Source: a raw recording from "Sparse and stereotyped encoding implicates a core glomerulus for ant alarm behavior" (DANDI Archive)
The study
The authors image odour-evoked calcium responses in the antennal lobe, the first smell centre of the brain, in living clonal raider ants (Ooceraea biroi). They ask how alarm pheromones are represented across its glomeruli and how alike this is between individuals.

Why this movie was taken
It is one of many recordings in the unilateral alarm pheromone set, in which several ants were given alarm pheromones; paraffin oil is the dataset's negative control. This worker (92-99 days into adulthood; ie1-DsRed, ObirOrco-QF2, 15xQUAS-GCaMP6s) received 12% 6-methyl-5-hepten-2-one from 2.3 to 7.3 s. GCaMP6s in olfactory sensory neuron axons brightens as calcium rises. Right antennal lobe; up is lateral, right is anterior, though the picture may be rotated or mirrored. Two-photon volumes at 0.83 per second, 40 frames, 0 to 47.18 s; 0.385 µm per pixel. Left: fluorescence, maximum projection of 8 of 33 planes (35-140 µm deep, 15 µm apart), dim planes brightened. Right: largest dF/F among those planes against the first two volumes, black (0% or less) to white (+168%). Falls are not shown there, and movement or depth drift can cause speckle, patches or bright edges. Sideways shifts were cancelled; bleaching was not corrected. Projection hides depth, and structures between the chosen planes may be missed.

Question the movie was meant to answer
Does calcium in the antennal lobe change when this odour is given and, if so, where, when and for how long?

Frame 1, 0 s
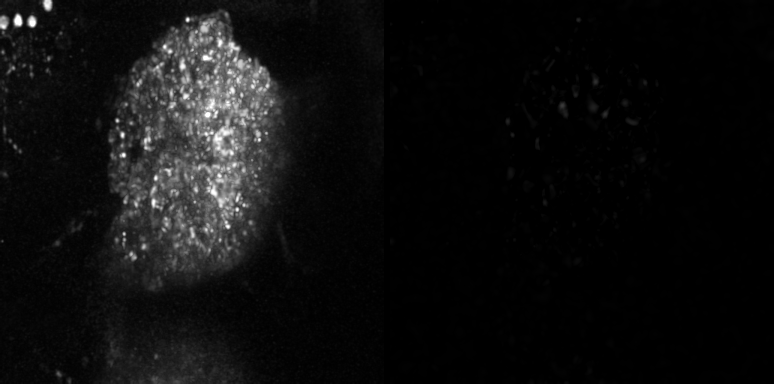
The antennal lobe of this living ant is at rest, about two seconds before the odour arrives. It is packed with the axon endings of olfactory sensory neurons, whose cell bodies sit in the antenna. Orco, the co-receptor shared by odorant-receptor neurons, drives GCaMP6s, so the signal reports calcium in these incoming axons, not in the lobe's projection neurons or local interneurons. In insects generally, neurons carrying the same receptor converge on one glomerulus, and clonal raider ants have roughly 500. Odour binding opens receptor-Orco channels, spikes travel to the lobe, and calcium entering the terminals triggers transmitter release. The test is which glomeruli 6-methyl-5-hepten-2-one, a volatile ketone, recruits, and for how long.

Resting GCaMP6s already outlines the oval lobe as dense bright varicosities and fibres, with one ring of terminals near its centre that probably marks the rim of a glomerulus; most glomerular borders are lost because several depths overlap. This brightness reflects indicator amount as well as resting calcium, so bright terminals need not be active. The dF/F map is nearly black, as expected for a volume that forms part of its own baseline, and its few faint specks, mostly in the lateral half, are probably noise or slight movement.

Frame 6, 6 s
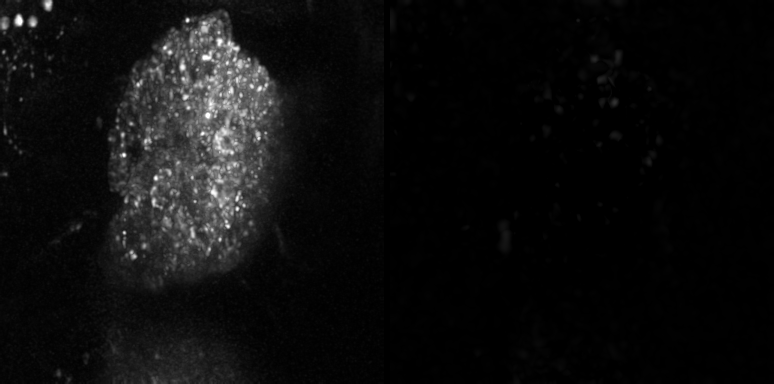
The odour has now been on for almost four seconds, yet the sensory axons show no strong, lobe-wide calcium rise. Most terminals keep their resting brightness, including the ring around the presumed glomerulus. Faint dF/F patches appear across the lobe in the first volume at odour onset, persist through 5 s, and have largely faded by 6 s with the odour still present. Brief firing that adapts could do this, but the patches are scattered and also occur in the dim tissue medial to the lobe, so a slight depth shift is at least as likely.

The best candidate for a real response is one compact patch at the posterior-medial edge, faint at onset, clearer by 4 s and still there at 6 s. Axons sharing a receptor would light up one glomerulus in this way. However, it is weak and lies on the lobe's border, where movement can mimic calcium entry, so its later time course must decide.

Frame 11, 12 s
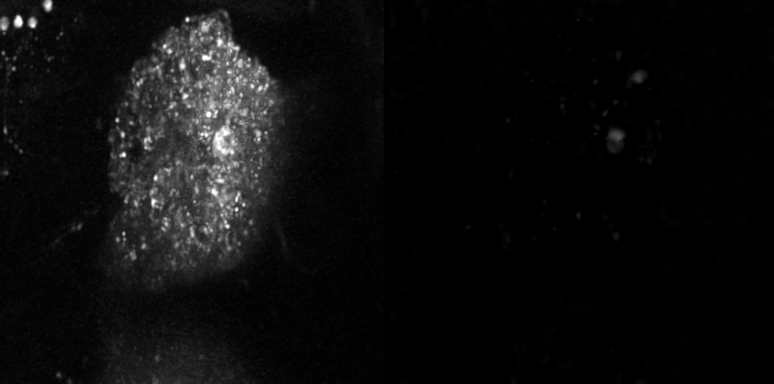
One group of sensory axons now shows a localised calcium rise that began around the end of the odour. The central ring of terminals starts to outshine its neighbours by 7 to 8 s, by roughly 10 to 15% compared with rest, and by about 25% at 12 s; hardly any other part of the lobe changes as much. The lobe as a whole dims by about a tenth over these seconds, so the dF/F map lags: the patch is faint at 8 s and distinct by 10 s. It begins on the lateral side and by 12 s includes a fainter medial part, giving a rounded, glomerulus-sized outline. Calcium entry into axons sharing one glomerulus fits this better than depth drift. A second, smaller patch appears at 12 s in the anterior-lateral lobe and needs confirmation.

An onset about five seconds after the valve opens is too slow for GCaMP6s or receptor-driven firing alone, but the odour must first travel from its vial to the antenna. In other recordings from this ant line, responses had typically not begun in the first five volumes (PMC11265976). Late arrival is therefore the likeliest reason for the lag, and the rise is compatible with a response to the ketone, though an offset response or spontaneous firing remain possible. The posterior-medial candidate from 6 s has faded to almost nothing, so it now looks more like border movement.

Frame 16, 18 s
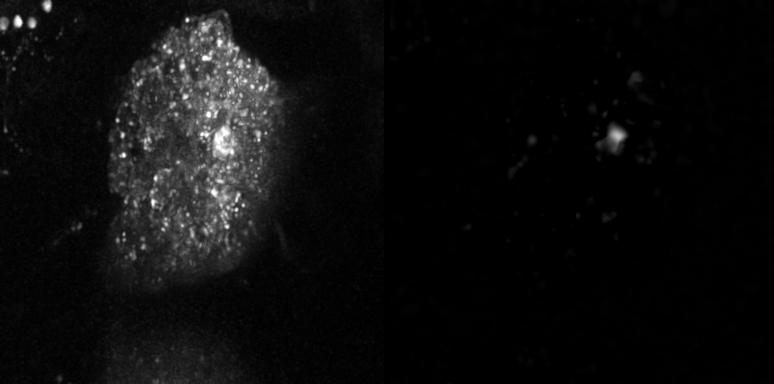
The sensory axons of the central glomerulus keep gaining calcium: their dF/F patch climbs steadily from 12 to 18 s, more than ten seconds after the odour ended. The lateral part of the ring stays strongest and the medial part weaker, while its fluorescence brightens and fills in. GCaMP6s fades within seconds once calcium falls, so a real signal this long needs continuing calcium entry, probably from ongoing firing. A brief response that is simply decaying would be shrinking by now. Odour lingering at or slowly reaching the antenna, or spontaneous activity, could sustain it.

The anterior-lateral patch persists to 17 s and is weaker at 18 s, so it was not single-frame flicker, though it stays faint. A small posterior spot appears by 15 s and also remains. Most other terminals are unchanged, arguing against large movement, but slow depth drift could still contribute, particularly to these weaker patches.

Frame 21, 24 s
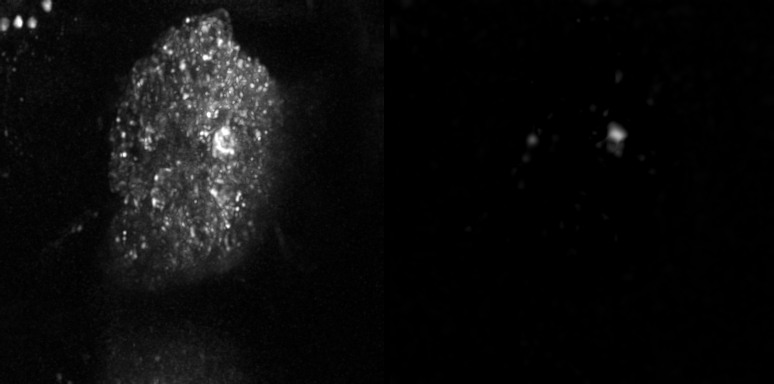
The central glomerulus's axons hold their calcium high instead of climbing further: their dF/F patch stays near its 18 s level through 24 s, nearly 17 s after the odour ended. Its lateral part remains strongest. A plateau this long implies that calcium entry still roughly balances clearance, probably through continued firing, whether driven by lingering odour or spontaneous. The terminals now form a clearer ring around a darker core, and the weaker medial part of the patch changes shape from volume to volume, so a small depth shift probably adds to the signal without easily explaining the sustained lateral rise.

The small posterior spot also persists, over a cluster of bright terminals, making it a plausible second, weaker site. The anterior-lateral patch has nearly gone by 21 s, leaving only a faint speck at 24 s, and other weak patches flicker. Activity therefore remains confined to very few sites, while most of the lobe shows no rise.

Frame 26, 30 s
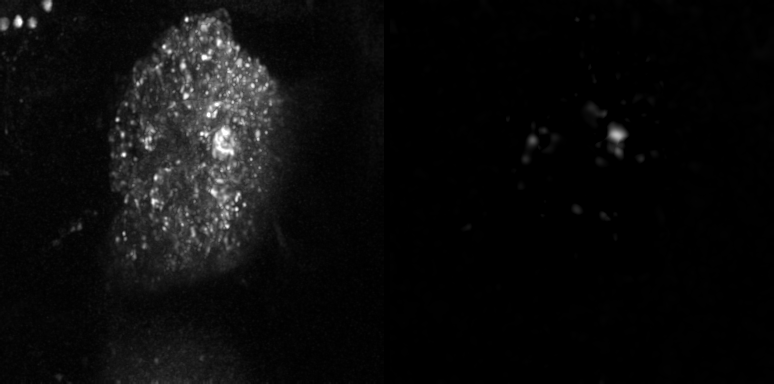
The central glomerulus's axons still show raised calcium at 30 s, almost 23 s after the odour ended, with no sign of recovery. Their dF/F patch keeps its 24 s level, roughly 100 to 120% in its lateral part, and compared with its neighbours the ring stays nearly 1.5 times as bright as at rest. The pattern of terminals within the ring hardly changes over these seconds, so fresh depth drift is not needed to hold the plateau, although a small earlier shift may add to it. Sensory axons can outlast a pulse in other insects: in Drosophila, some glomeruli keep raised calcium in these axons after the odour stops (PMC5960692). A plateau this long after a five-second pulse still needs a sustaining cause, and persistent firing, odour lingering at the antenna or a changed resting state could all provide it.

The posterior spot persists, with faint companions nearby, and a small medial spot holds from about 27 s. A weak patch just posterior-lateral to the central glomerulus comes and goes between volumes, so noise or movement explains it better than sustained recruitment. Most terminals remain unchanged.

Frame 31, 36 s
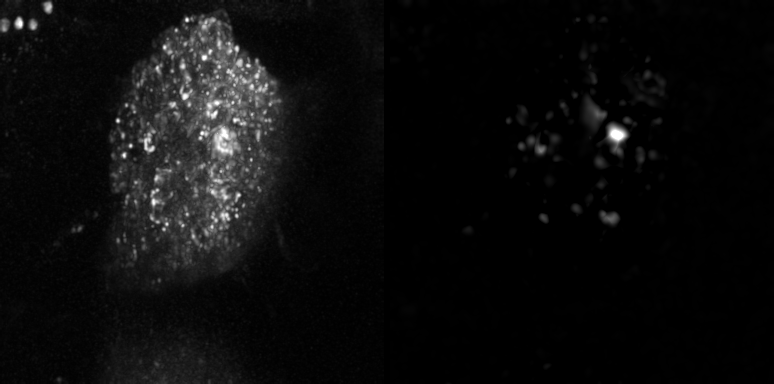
The central glomerulus's axons show a further calcium-like rise, but tissue movement probably explains much of this late increase. Their lateral patch leaves its plateau after 30 s and reaches the top of the dF/F scale by 34 s, nearly 27 s after the odour ended. Meanwhile small rises appear among terminals across much of the lobe, especially from 34 s, and the posterior-lateral patch enlarges.

Broad recruitment of many receptor types this late is an unlikely response to a five-second odour pulse. The central ring does not brighten to match its dF/F climb; compared with its neighbours it even dims slightly, and its outline blurs. The posterior terminals regroup into a hook, and dF/F there forms a broken rim around a dark centre. A depth shift bringing different terminals into the sampled planes fits these changes best. It makes the late amplitude unreliable, but it does not undo the earlier rise, which developed while the surrounding terminals kept a steady pattern. Continued firing could still contribute to the central signal.

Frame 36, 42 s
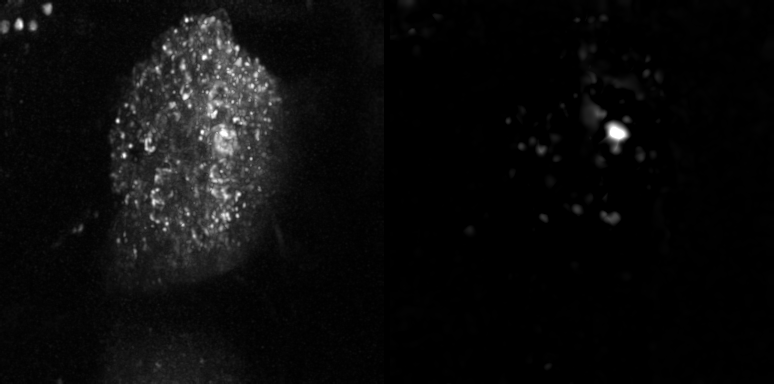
The central glomerulus's axons keep their high calcium-like signal through 42 s, nearly 35 s after the odour ended, and still show no clear recovery. The lateral part stays at the top of the dF/F scale, where any further rise or small dip would be hidden, but its saturated area widens slightly and a short medial extension becomes clearer. The ring beneath it looks rounder and more filled in.

The weaker sites behave differently. Scattered terminals fade and return together between volumes, while the posterior hook stays in place although dF/F around it weakens. Axons of many receptor types are unlikely to switch on and off in step this quickly, so small tissue movements around a lasting depth shift fit better. The central patch does not fade with them, which restores some weight to a local calcium rise there, probably from continued firing, on top of drift. Such a lack of decay is unusual after a five-second pulse, but it bears on what sustains the signal rather than on what started it.

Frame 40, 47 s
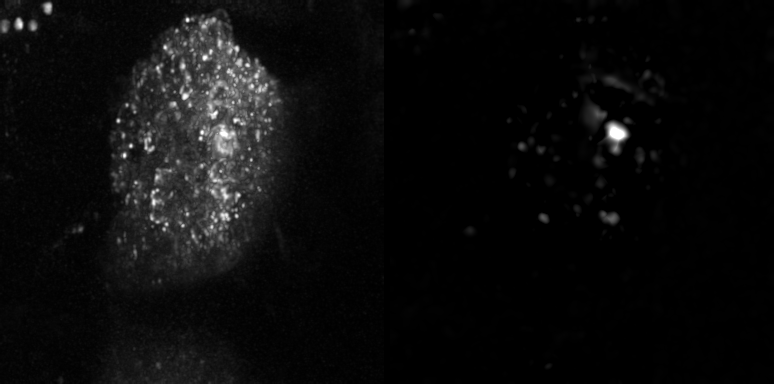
The central glomerulus's axons end the recording with their calcium-like signal still high, almost 40 s after the odour stopped, so its duration cannot be measured. The lateral part stays saturated and the short medial extension persists. Uncorrected bleaching would lower this signal, so it cannot have created the rise. Prolonged firing, lingering odour or a changed resting state, with some depth drift added, remains possible.

A faint band in the anterior-lateral lobe, barely present at 42 s, strengthens by 44 s and stays to the end. It is drawn out rather than glomerulus-shaped, so shifting tissue probably explains it better than new recruitment. Most weaker terminals, including those around the posterior hook, dim together at 46 s and return at 47 s, again suggesting small movements.

This trial therefore shows one strong local rise that begins around odour offset and outlasts the recording. In another trial of this ant the same ketone raised the glomerulus at the matching position, again from about 7 s to the end, whereas 4-methyl-3-hexanol left it silent and activated others. That makes a ketone-driven response likely, although a paraffin-oil trial is still needed to exclude the solvent and the valve.

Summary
Odorant-receptor neurons in the antenna send axons into the lobe, where axons sharing a receptor generally converge on one glomerulus. Spikes bring calcium into their terminals, which GCaMP6s reports. At rest (0 s) the terminals outlined the lobe, with one presumed glomerulus as a central ring. During most of the odour (2.3 to 7.3 s) dF/F showed only faint, scattered patches, probably a slight depth shift, and a weak posterior-medial candidate that faded by 12 s. The central ring began to outshine its neighbours by 7 to 8 s, carried a clear dF/F patch by 10 s, climbed to 18 s and stayed roughly level to 30 s, when compared with its neighbours it was nearly 1.5 times as bright as at rest. Its lateral part then rose again, reached the top of the scale by 34 s and never recovered. That late climb came with weak patches across the lobe and a changed pattern of terminals, without matching brightening of the ring, so tissue movement probably contributes to it. Most terminals showed no lasting increase.

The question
The answer is probably yes. Calcium rises in one place, the axons of the central glomerulus. The rise starts around odour offset (7 to 8 s), is clear from 10 s and is still high at 47 s, so it lasts at least 37 s and its full duration cannot be measured. The start lags valve opening by about five seconds, probably because the odour takes time to reach the antenna; in other recordings from this ant line, responses had typically not begun in the first five volumes (PMC11265976). A second trial of this ant with the same ketone raised the matching glomerulus from about 7 s to the end, while 4-methyl-3-hexanol left it silent and activated others. A link to 6-methyl-5-hepten-2-one is therefore likely, though no paraffin-oil trial was compared. Depth drift makes the amplitude after 31 s unreliable. Brief, weak or between-plane responses, and decreases, could have been missed.

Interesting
1. The central rise does not decay. Lingering ketone, persistent firing or a changed resting state could sustain it, with drift adding late. In the 4-methyl-3-hexanol trial, one strongly responding glomerulus returned to baseline within about 20 s of its peak, so the axons and the odour delivery can recover within a recording. I am fairly confident of an odour-linked rise, but not of what prolongs it. Measuring odour at the antenna, longer recordings, paraffin-oil trials and a calcium-independent label to track depth would separate these.

2. In dF/F the lateral part stays stronger than the medial part from 12 to 47 s, yet the projected fluorescence of the two halves rises by similar proportions to 30 s. The asymmetry may therefore reflect a dim baseline in one plane, or two glomeruli overlapping in projection, rather than stronger activity. Single-plane dF/F and a glomerular boundary stain would test it.

3. The ring's dark core is clearest at rest and partly fills as calcium rises, from about half the rim's brightness to over three-quarters by 18 s. Fine sensory terminals with little resting signal may reach the core, or active axons above or below may overlap it. Confidence is low, since projection hides depth. High-resolution stacks with synaptic and projection-neuron labels would show this.

